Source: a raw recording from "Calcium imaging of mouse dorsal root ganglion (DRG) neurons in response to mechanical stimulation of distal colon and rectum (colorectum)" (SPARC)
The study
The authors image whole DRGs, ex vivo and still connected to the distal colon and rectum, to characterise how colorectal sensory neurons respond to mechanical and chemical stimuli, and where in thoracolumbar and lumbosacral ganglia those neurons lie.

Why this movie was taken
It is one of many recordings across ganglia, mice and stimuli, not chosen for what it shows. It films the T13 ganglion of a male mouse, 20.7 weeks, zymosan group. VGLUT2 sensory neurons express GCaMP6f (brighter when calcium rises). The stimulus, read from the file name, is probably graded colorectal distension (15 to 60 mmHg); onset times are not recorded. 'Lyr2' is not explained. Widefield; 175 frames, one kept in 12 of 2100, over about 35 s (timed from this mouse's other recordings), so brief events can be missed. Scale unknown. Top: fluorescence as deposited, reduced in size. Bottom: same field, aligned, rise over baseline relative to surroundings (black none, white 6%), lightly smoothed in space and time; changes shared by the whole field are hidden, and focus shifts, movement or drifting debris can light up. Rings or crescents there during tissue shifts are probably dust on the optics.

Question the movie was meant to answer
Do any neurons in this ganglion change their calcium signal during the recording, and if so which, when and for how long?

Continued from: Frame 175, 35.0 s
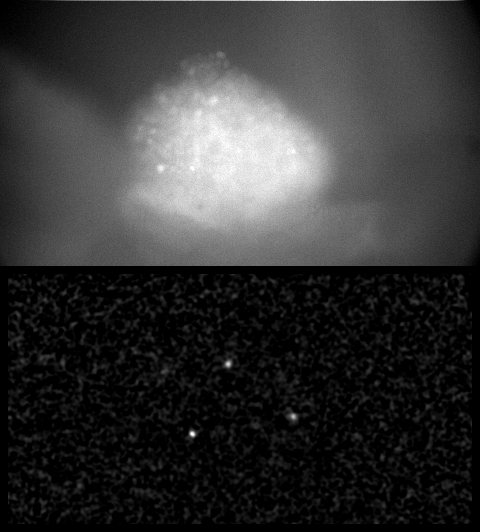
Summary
Spikes from peripheral endings, or arising within the ganglion, admit calcium into sensory somata. GCaMP6f brightens, then dims as pumps and exchangers clear the load. About fifteen T13 neurons appeared to do this on separate schedules. At 0 s a tapered-end soma was already raised; it faded slowly from 7.6 s to about 15 s and rose weakly again from 17.5 to 20 s. A small neuron away from that end fired two short bursts, over by 3.4 s, and one nearer the outer edge showed two bouts, ending at about 8.6 and 16.1 s. An edge neuron jumped at 13.7 s and cleared by 20.5 s. The central neuron rose from 15.5 s, cleared by about 22.1 s and fired again from 32.4 s. A deeper cell rose weakly at 11 to 14.5 s and stayed raised from 16.7 s almost to the end. A middle cell and one beside the tapered-end soma fired repeatedly, and an upper cell was still raised at the end.

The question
Yes, some neurons change their calcium signal. The clearest are the edge neuron (13.3 to 20.5 s), the central neuron (15.5 to 22.1 s, then 32.4 s to the end), the upper neuron (from 21.3 s, and strongly from 27.8 s to the end) and the middle neuron (13.1 to 15.3 s, 25.5 to 29.4 s, with weaker bouts after). Cells active at the first or last frame have minimum durations only. Diffuse sources, especially at the lower margin, are probably moving tissue. Stimulus times are not recorded, but the surrounding tissue shifts in four blocks, at about 6 to 11, 12.7 to 17.5, 19.2 to 23.8 and 25.4 to 30.5 s, probably the pressure steps; earlier lumbosacral experiments used four 5-second steps [PMC6513768]. No neuron followed all four. The edge neuron matched only the second and stayed quiet in the later, probably stronger ones; the middle neuron rose near the second and fourth but skipped the third. Distension-evoked firing is therefore unproven.

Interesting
1. The central neuron fired two strong bouts whose onsets were about 17 s apart, the second after the last probable step. In another recording of this ganglion, with mucosal shear, the same soma was already rising before the tissue shift that probably marks flow. Ongoing firing, perhaps linked to zymosan, is the simplest reading; gut contractions are an alternative. Inflamed mice show spontaneous activity in these ganglia that nerve block silences [PMC11017743]. Logging colonic pressure, then blocking the nerve, would separate these.

2. The deeper neuron stayed modestly raised for about 18 s while others fired and cleared. This could be low-rate tonic firing or slow calcium handling; slow focus drift is less likely because a bright resting soma stayed steady. My confidence is moderate. Simultaneous electrical recording, or tetrodotoxin plus a sodium-channel blocker effective on resistant channels, would test it.

3. The brightest resting soma showed no clear rise at any time. It may express more GCaMP6f, hold high resting calcium, or be damaged; I cannot choose. Depolarising it with potassium would test responsiveness, and a calcium-independent or ratiometric indicator would separate expression from calcium.

